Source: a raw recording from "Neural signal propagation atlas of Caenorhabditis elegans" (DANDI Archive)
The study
The authors activate single head neurons of immobilized, awake C. elegans one at a time with a cell-sized two-photon spot, image calcium across the head, and compare how activity propagates with the anatomical wiring.

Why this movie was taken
It is one excerpt of many recordings (113 wild-type-background animals, up to 40 min each, a mostly random neuron about every 30 s) and was not chosen for its content. Worm 9 is an L4 of strain AML462, with nuclear GCaMP6s (brighter = more calcium) and the light-activated actuator GUR-3/PRDX-2 in its neurons. Small spots are neuronal nuclei; much larger blobs are probably not neurons. Left: fluorescence. Right: change from the first 7 s (orange up, blue down, saturating at ±87%, each frame averaged with the one before). A ring marks the aim from 3 s before each pulse, red during it: ASHL at 7.2–7.7 s, an unidentified neuron at 38.0–38.5 s. Each frame is a maximum projection of about 25 planes, 2 per second, 0–58.49 s; depth is lost. Motion and bleaching are uncorrected: movement gives paired orange and blue edges, and a flash only during a pulse may be artefact. Scale not recorded; the view may be rotated or mirrored.

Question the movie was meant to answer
Does calcium change in the targeted neuron or in other neurons around each pulse, and if so where, when and in which direction?

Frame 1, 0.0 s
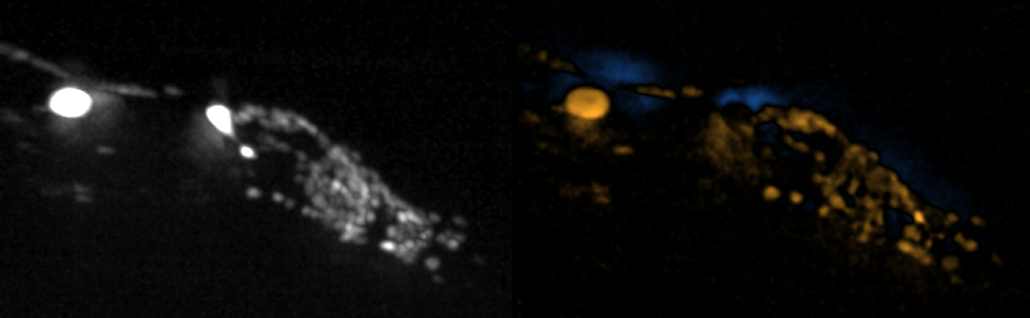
The head nervous system of an L4 worm is at rest before any stimulation. Its neurons are packed into ganglia around the nerve ring, where they communicate through chemical synapses, gap junctions and neuropeptides. Many C. elegans neurons signal with graded potentials, and calcium entering during depolarisation reaches the nucleus, where GCaMP6s reports it with a lag. The crowded small spots are these neuronal nuclei. The thin strand running away from them is probably part of a nerve cord, and the two much larger bright bodies are probably not neurons; coelomocytes are one possibility.

The experiment will soon drive ASHL, a glutamatergic nociceptor that in other work triggers avoidance through interneurons such as AVA, AVD and AIB [PMC10770330]. Light acting on GUR-3/PRDX-2 should depolarise it, and any calcium change elsewhere would suggest where its signal travels.

No target ring is present, so activity now is spontaneous. Nearly every nucleus, and one large non-neuronal body, reads above the 7 s average, while diffuse glow alongside the tissue reads below it. Neurons and non-neurons rising together is unlikely to be synchronous firing; sharp structures up and blurred glow down is what a difference in sampled depth would give, and this first volume is the only one with no predecessor to be averaged with. It therefore does not establish which neurons are active.

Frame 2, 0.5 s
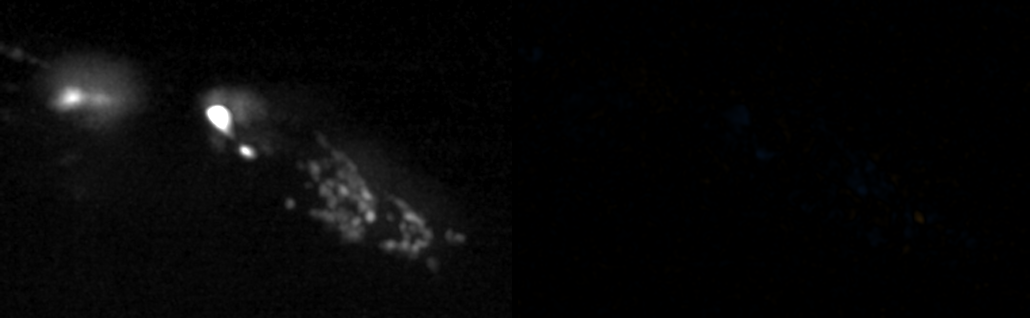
The head neurons are most likely still at rest, and the abrupt change reflects which depths of the worm were sampled rather than their activity. Within half a second one large, probably non-neuronal cell goes from a sharp oval to a small core in a diffuse halo, part of the cord-like strand disappears, and many neuronal nuclei drop out together. Calcium could not plausibly do this: GCaMP6s usually takes about a second or more to decay, and a fall in calcium would dim a cell without blurring its outline. Bleaching is also unlikely, because diffuse glow brightened while the cells dimmed.

The two volumes therefore probably covered different planes, and the first, which resolves more nuclei and a sharper large cell, covered the ganglia better. The nuclei that remain now sit close to their 7 s average, but this reading blends the two volumes and says little about either alone. One nucleus toward the far end of the ganglia reads faintly high, too weakly to call spontaneous firing. A response to the coming ASHL pulse will have to be judged between volumes that cover the same depths.

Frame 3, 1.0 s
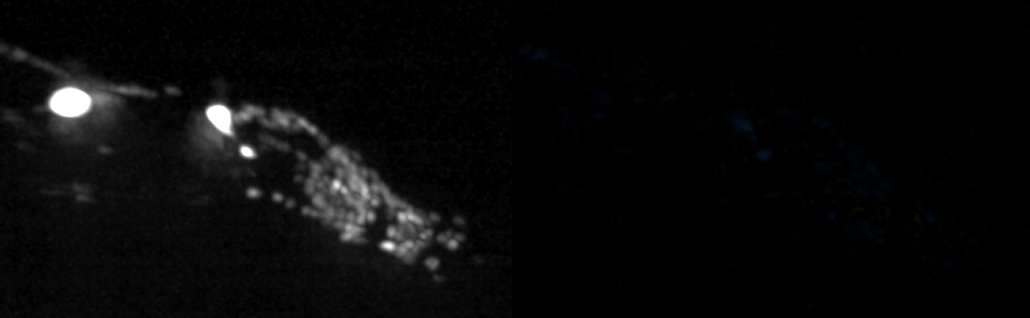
The head neurons give no sign of a coordinated response, and none is expected before stimulation. The first large, probably non-neuronal cell is a sharp oval again, the cord-like strand is back, and a chain of neuronal nuclei reappears between the second large body and the main ganglia. Cells at different depths, returning together with restored outlines within half a second, point to sampling rather than calcium entry. The second large body stays sharp throughout, so it probably lies at a depth that both volumes cover.

The 0.5 s volume was thus the incomplete one. Because each change reading averages a volume with the one before, most of this alternation cancels, which would explain why only weak changes show now. If coverage keeps alternating, an ASHL response will be convincing only if it outlasts several volumes and is confined to particular nuclei.

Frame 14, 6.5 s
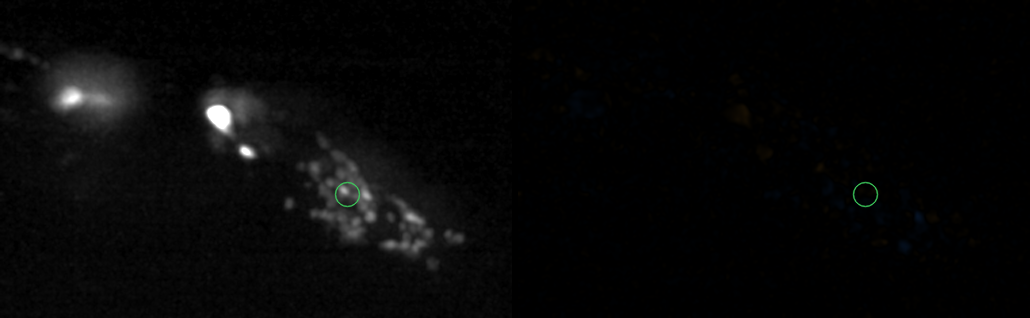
Most head neurons stay at rest up to the eve of the ASHL pulse, but one is already changing. A nucleus toward the far end of the ganglia slips steadily: compared only with volumes of the same kind, its signal falls by about 40% over the first 6 s, while the ganglia as a whole hardly change, so a slow fall in its calcium explains this better than bleaching. A second nucleus near it begins to dim at about 6 s. Elsewhere the nuclear pattern barely changes: whole-second volumes show the fuller ganglia, and half-second ones a sparser set.

The regular alternation supports the sampling explanation, perhaps because the focus sweeps up and then down. The halo around the first large cell therefore says nothing about its physiology.

The aim now sits in the densest cluster of nuclei, probably near the nerve ring, where nuclei read close to baseline. With depth lost, any of them may be ASHL or a cell above or below it. The quiet does not mean the neurons are silent: tonic calcium or graded voltage changes too small to alter GCaMP6s would be missed. It does give a steady reference for most cells.

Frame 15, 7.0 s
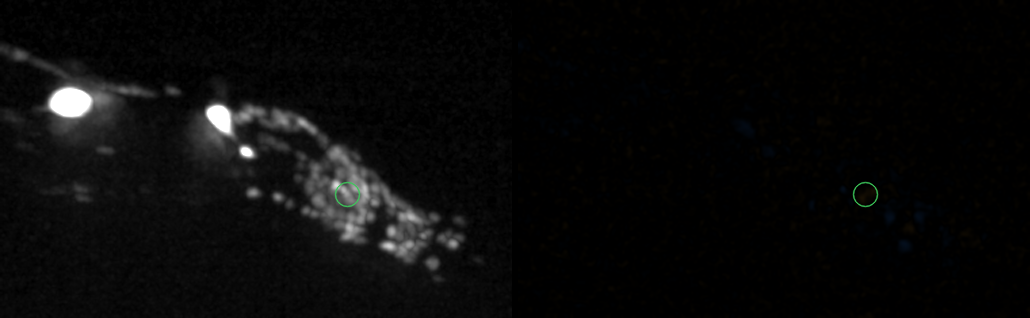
ASHL's drive is probably just beginning. A faint haze across the whole field suggests that light from the pulse, due at 7.2 s, already reaches the end of this volume. The centre of the aim reads about a fifth brighter than in earlier fuller volumes, but one volume that includes laser light cannot show that calcium has entered. The nucleus toward the far end that was slipping, and the one near it, stay below baseline; both began before the pulse, so ASHL cannot have caused it. The first large cell's sharp outline and the cord-like strand return with the fuller ganglia, which is sampling depth again.

The fuller view suggests the anatomy. The beaded strand probably holds ventral cord motor neurons, and the chain leading to the main cluster may be the retrovesicular and ventral ganglia. The nucleus-poor gap beyond that cluster may be the nerve ring, where neurites synapse, with the anterior ganglion further on. The aim would then lie in the lateral ganglion, where ASH cell bodies are known to sit.

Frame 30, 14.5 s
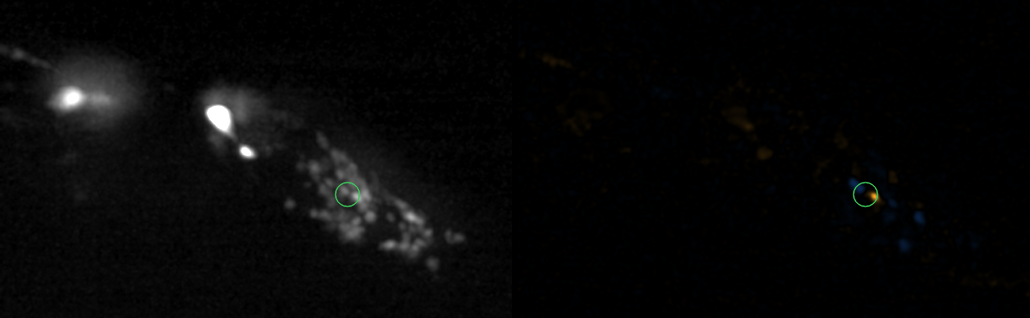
ASHL's pulse is followed by opposite changes in neighbouring nuclei at the aim. In the fuller volumes a nucleus near the aim's centre is about a third brighter at 8.0 and 9.0 s, more than any other spot in the ganglia, and stays raised. This is a weak, prompt rise at one depth only, since the sparser volumes lack it, and it could be ASHL.

A second nucleus, at the edge facing the presumed nerve ring, starts to brighten at about 12 s, some 4 s after the pulse, and has roughly doubled by 14.5 s. On the opposite side a nucleus that was bright at rest dims from about 10 s and has lost about 40%. Both show in volumes of either kind, and the tissue moves far too little within the plane to produce them. The fall has the wrong sign for direct GUR-3 drive, so inhibition from a neighbour or a spontaneous decline is likelier; local refocusing is not excluded.

Two nuclei beyond the presumed nerve ring stay low, but they began before the pulse. The broad weak rise at 13.0 s includes the second large body and the cord, so tissue shift explains it better than signalling.

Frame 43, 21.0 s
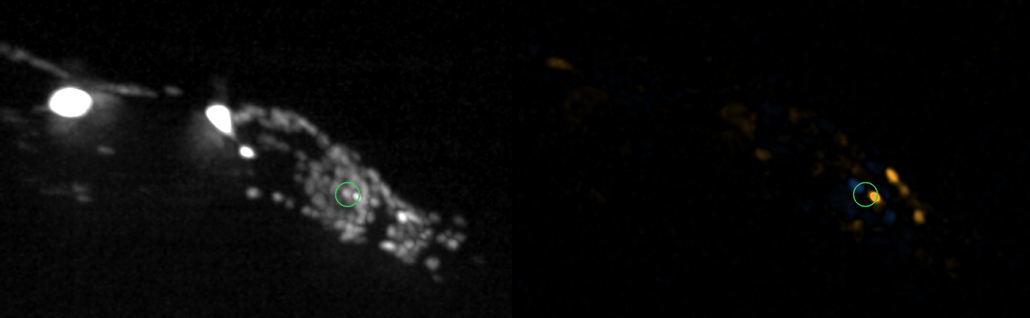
A small group of head neurons enters a sustained, staggered calcium rise. The nucleus at the edge of the aim keeps climbing. A second, toward the presumed nerve ring, rises at about 16 s, and a third, beyond it, climbs out of its earlier low from 16 s and is clearly above baseline by 19 s. All three are strongly raised at 21.0 s, when a fourth, weaker nucleus between the last two joins.

Compared with volumes of the same kind, the first two rise at both sampled depths and the third in the fuller set only. The changes stay confined to particular nuclei while the cord and large bodies only flicker, so calcium explains them better than drift. The resting-bright nucleus on the other side of the aim moves the opposite way and has lost half its signal by 17 s.

The third nucleus is one of the two that were below baseline, so that low reading was not lasting inhibition.

Onsets about 4–12 s after the pulse are too late for nuclear lag alone. Slow recurrent or peptide signalling after ASHL is possible, but a spontaneous shared network state, known in immobilized worms [PMC6624016], fits equally well.

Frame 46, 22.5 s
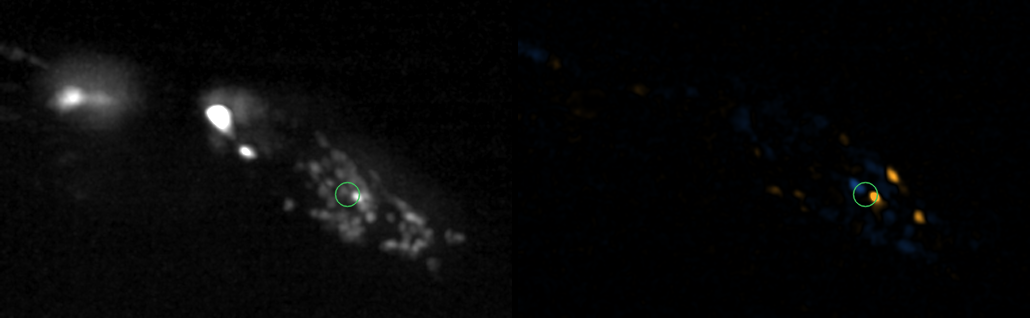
The active neurons hold their calcium high, so the staggered rise has become a shared plateau. The nucleus at the edge of the aim is now about three times its resting brightness, and those toward and beyond the presumed nerve ring stay strongly raised. Because GCaMP6s would normally have begun to fade over a few seconds, calcium is probably still entering, through a depolarised plateau or continued synaptic drive. In other work, groups of head neurons in immobilized worms switch together between such states, including those that command reversal [PMC6624016]; whether these cells belong to that group is unknown.

The weaker signal between the second and third nuclei dips by 22.5 s, so it is too early to call that cell recruited. At that time many nuclei, the second large body and the cord read slightly low together, which suggests a small tissue or focus shift rather than inhibition. The three nuclei stay bright despite it, which supports a real calcium rise. The plateau still does not separate a late ASHL effect from spontaneous activity.

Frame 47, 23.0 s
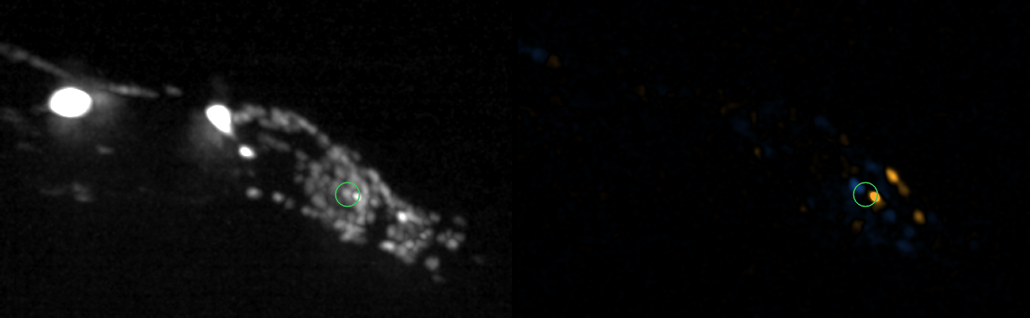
The three active head neurons keep their calcium plateau, with no new cell clearly joining and none dropping out. The nucleus at the edge of the aim and the two toward and beyond the presumed nerve ring all stay strongly raised, so calcium is probably still entering them. Their neighbours remain near or below baseline, so the activity is still selective rather than a general rise in excitability.

Weaker signal reappears beside the second nucleus, on the side facing the third. It lies about two nuclear widths away, too far for slight movement of the bright nucleus to explain, so it is probably a separate, weakly active neighbour whose dip half a second ago was brief. It still needs to persist.

The first large cell's sharp outline and the cord return only because this volume covers more depth. Mild dimming in the second large body and the cord still favours a small shift over inhibition. Nothing here links the plateau to ASHL.

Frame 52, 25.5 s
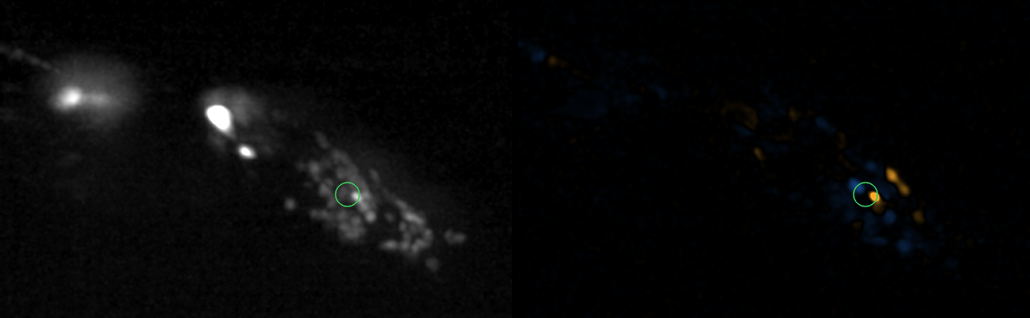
The plateau loosens: two of the three active neurons hold their calcium, while the third begins to lose some. The nuclei at the edge of the aim and toward the presumed nerve ring stay strongly raised, but the nucleus beyond the ring, still bright at 24.5 s, is clearly weaker at 25.0 and 25.5 s. Comparing only the fuller volumes, which are the ones that sample it, its rise drops from about 75% to about 45%, so alternating depth is not the cause. Calcium influx there has probably slackened, leaving pumps and buffers to clear it. The last of the three to rise is thus the first to weaken, which argues against one rigidly shared state.

The signal beside the second nucleus persists and strengthens, so a weakly active neighbour is now likely.

The strongest low reading is the resting-bright nucleus across the aim, at about half its starting signal at both sampled depths; a real calcium fall is likelier there than in the patchier, fainter lows. Faint edges around the second large body from 24.5 s still point to a small tissue movement.

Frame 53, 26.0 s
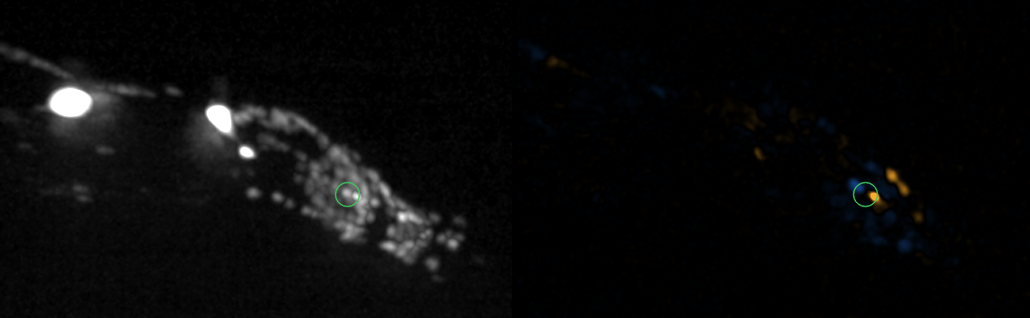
The two remaining active head neurons hold their calcium plateau, and the third stays at its lower level instead of dropping further. The nuclei at the edge of the aim and toward the presumed nerve ring remain strongly raised, so calcium is probably still entering them. The nucleus beyond the ring is weaker but still above baseline. Half a second is too short to tell slow clearance of calcium from reduced, continuing influx. The signal beside the second nucleus also persists, which modestly favours a weakly active neighbour over movement.

No new neuron clearly joins. Low readings among nearby nuclei keep the same pattern while the edges around the second large body weaken, so movement of that body need not explain them; local shift or a modest calcium fall both remain possible.

The first large cell's sharp outline, the cord and scattered nuclei return with the fuller depth coverage, not through activity.

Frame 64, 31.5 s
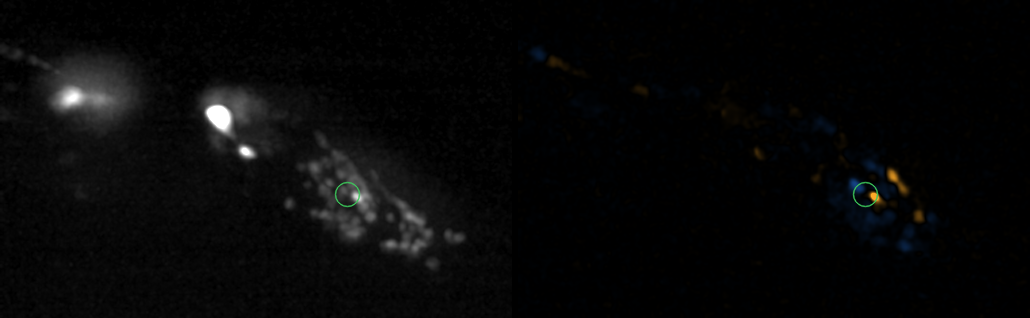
The active head neurons settle into a long plateau. The nucleus at the edge of the aim has now been raised for about 19 s and the one toward the presumed nerve ring for about 15 s, and both stay strong through 31.5 s. GCaMP6s decay alone would be unlikely to hold them up this long, so calcium probably keeps entering through sustained depolarisation or recurrent input.

The third nucleus, beyond the ring, climbs slowly back instead of continuing to fade, so its influx has partly recovered. The signal beside the second nucleus has nearly doubled from rest and lasts, so this neighbour has joined the plateau. From about 28 s a nucleus at the cluster edge facing the second large body also brightens in the fuller volumes.

The resting-bright nucleus across the aim stays at less than half its starting signal, and a nucleus beside the third begins to fall. These changes are opposite to the active cells', while the ganglia as a whole dim by only a few percent, so general bleaching cannot explain them. Opposing activity within a shared network state is plausible, though refocusing remains possible. With no pulse in this interval, the plateau is maintained by the network or by the cells themselves, and its link to ASHL remains unproven.

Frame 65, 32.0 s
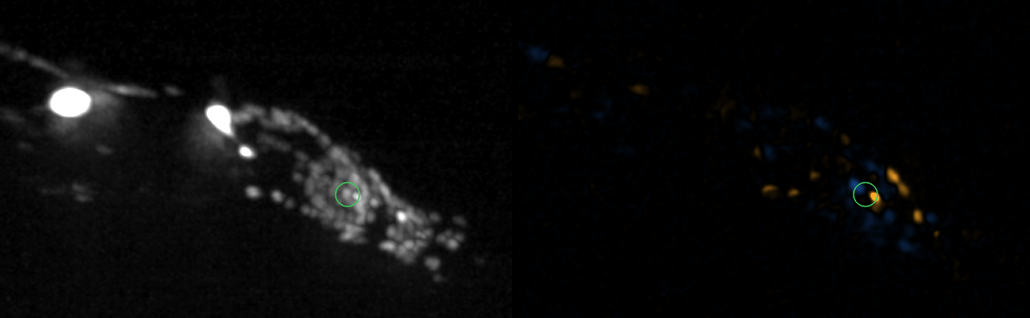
The three active head neurons keep their calcium plateau. The nuclei at the edge of the aim and toward the presumed nerve ring stay strongly raised. The third, beyond the ring, has strengthened: in this fuller volume it is back at about the level it held before it weakened at 25 s. Calcium influx is probably balancing clearance again, and the signal beside the second nucleus persists too.

The possible newcomers are two nuclei at the edge of the main cluster that faces the second large body. They read modestly above baseline together, where little showed at 31.5 s. The same pair brightened together at 20 s and again, more weakly, at 22 s, fading each time within a second or so, so a brief local shift or change in focus is likelier than shared input.

Nearby low readings keep their pattern, which leaves opposing activity possible but unproven. The first large cell's sharp outline and the cord return with the sampled depth, not through activity. The next pulse is still 6 s away, so none of this is a response to it.

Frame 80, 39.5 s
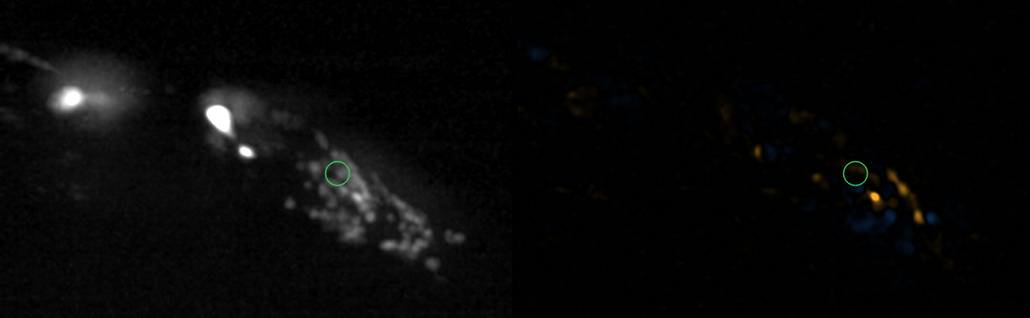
The second stimulated neuron shows no clear calcium response yet, while membership of the older plateau is already shifting. A second after the pulse ends there is only a faint rise at the new aim; nuclear GCaMP6s lags depolarisation, so a slow or weak response is still possible. The faint haze across the field during the pulse is probably stray light.

Before the pulse, the nucleus toward the presumed nerve ring loses nearly half its rise from about 34 s in the fuller volumes, just as its neighbour toward the third nucleus reaches its own peak at 36–37 s. Activity thus moves between adjacent cells without any stimulus. The nuclei at the former ASHL aim and beyond the ring stay raised across the pulse, so it neither started nor ended their influx.

The two possible newcomers facing the second large body rise again only briefly, with paired bright and dark edges, so movement explains them. Another nucleus at that edge stays raised for longer and may be weakly recruited. A broader rise at 37.0 s included the large body, suggesting a focus or tissue shift, which may also contribute to a partial recovery of the resting-bright nucleus across the ASHL aim. Nuclei below that aim remain low.

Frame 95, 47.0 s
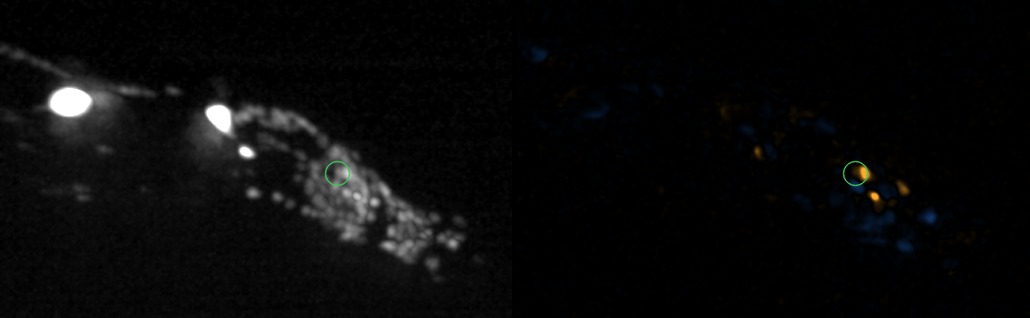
A neuron at the edge of the second aim enters a strong calcium rise, while the older plateau breaks down. In the fuller volumes its nucleus is about 30% above rest at 40 s, under 2 s after the pulse ended, climbs unevenly, then steepens and has more than doubled by 45 s. Volumes of both kinds show the steep rise, and it far exceeds the flicker around the large bodies, so a real calcium increase is likely. It may be the target responding slowly or a neighbour receiving delayed input. The sparser volumes already hinted at a weak rise before the pulse, and with two pulses spontaneous activity cannot be excluded.

The nucleus by the former ASHL aim stays about twice its resting brightness. The one toward the presumed nerve ring falls to near baseline by 44 s, and the one beyond it does so by 47 s, so calcium influx there has probably slackened. The neighbour between them stays moderately raised. Cells that shared the plateau have now separated, though the pulse need not have caused it, since the first of these declines began before it. The resting-bright nucleus across the ASHL aim dims again, so its low reading is not simple bleaching.

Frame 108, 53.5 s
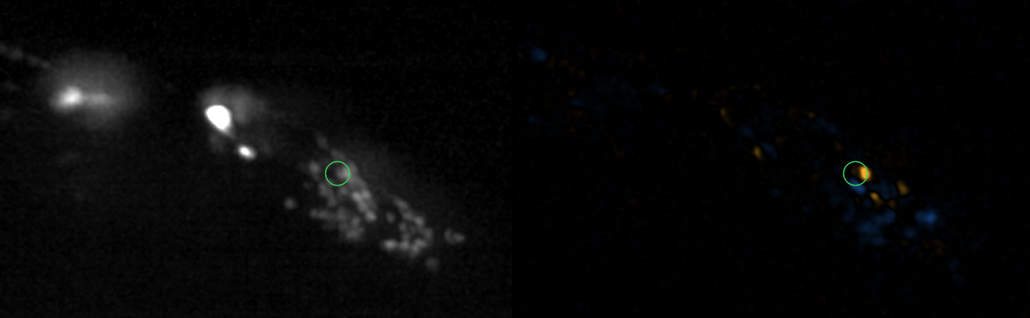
The neuron at the edge of the second aim holds its strong calcium rise, while the longest-active cell is losing its own. The new nucleus stays at about two and a half times its resting brightness or more in volumes of both kinds, too long for a single brief influx, so calcium is probably still entering through sustained depolarisation or recurrent input. It could be the target or a neighbour.

The nucleus by the former ASHL aim has been easing since about 30 s, which the change reading hides because it saturates. It falls from about double its resting brightness at 48 s to about half above rest at 53 s, so influx is slackening and pumps are clearing calcium. The one toward the presumed nerve ring stays near baseline; the moderate, fluctuating signal there belongs to its neighbour. Activity is thus passing from one set of cells to another, by competition or coincidence.

One of the nuclei beyond the ring, low since before ASHL's pulse, recovers between 49 and 53 s and ends slightly above its starting level. Its low reading was therefore reversible, not bleaching. Another, beside the third cell, stays about 40–50% down, and nuclei below the former aim stay modestly low.

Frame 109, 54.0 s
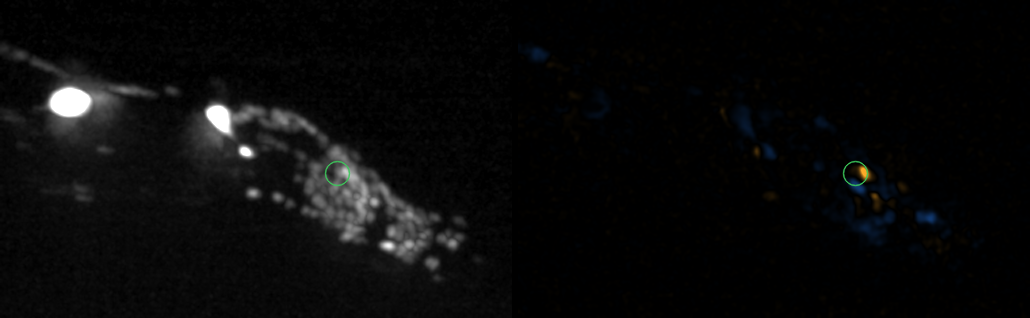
The neuron at the edge of the second aim keeps its calcium high, and no other cell clearly joins or drops out. Its nucleus is about as strongly raised as half a second ago, although this volume covers different depths, so calcium influx probably still balances clearance about 9 s after the rise steepened. Nearby nuclei from the older active group carry only weak, patchy signal, consistent with influx having slackened there, though half a second cannot show whether they are still declining.

The low nuclei below the aim and the one beside the third cell, beyond the presumed nerve ring, remain as low as before. The nucleus there that had recovered stays bright, so cells beyond the ring are changing separately rather than dimming together. Faint edges around both large bodies suggest a small tissue movement. The first large cell's sharp outline, the cord and the fuller ganglia return with depth coverage, not through activity.

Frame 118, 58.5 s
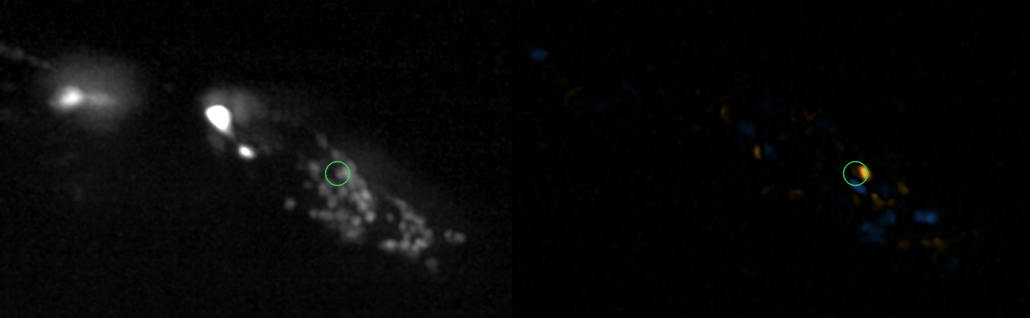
The neuron at the edge of the second aim is still strongly active as the recording ends, about 14 s after its rise steepened. Its nucleus remains more than twice its resting brightness in volumes of both kinds, so calcium influx probably nearly balances clearance. The nucleus by the ASHL aim has declined to roughly a third above rest, and the rest of the older group shows only weak, patchy signal.

A faint broader rise from 55.0 to 56.0 s takes in the first large body and the cord, then subsides by 58.0 s; a small tissue or focus shift explains that better than recruitment. Low readings across the ASHL aim, below it and beside the third cell outlast that shift. General bleaching cannot explain them, since the ganglia as a whole have dimmed by only a few percent, so lasting calcium reduction or local refocusing remains.

Overall, each pulse was followed by a weak early rise at its aim, then by strong rises at the aim's edge that began within about 2–4 s and steepened over several more. Slow recruitment by the stimuli fits, but so do spontaneous network states. Two pulses cannot separate these; repeated stimulation of the same neurons could.

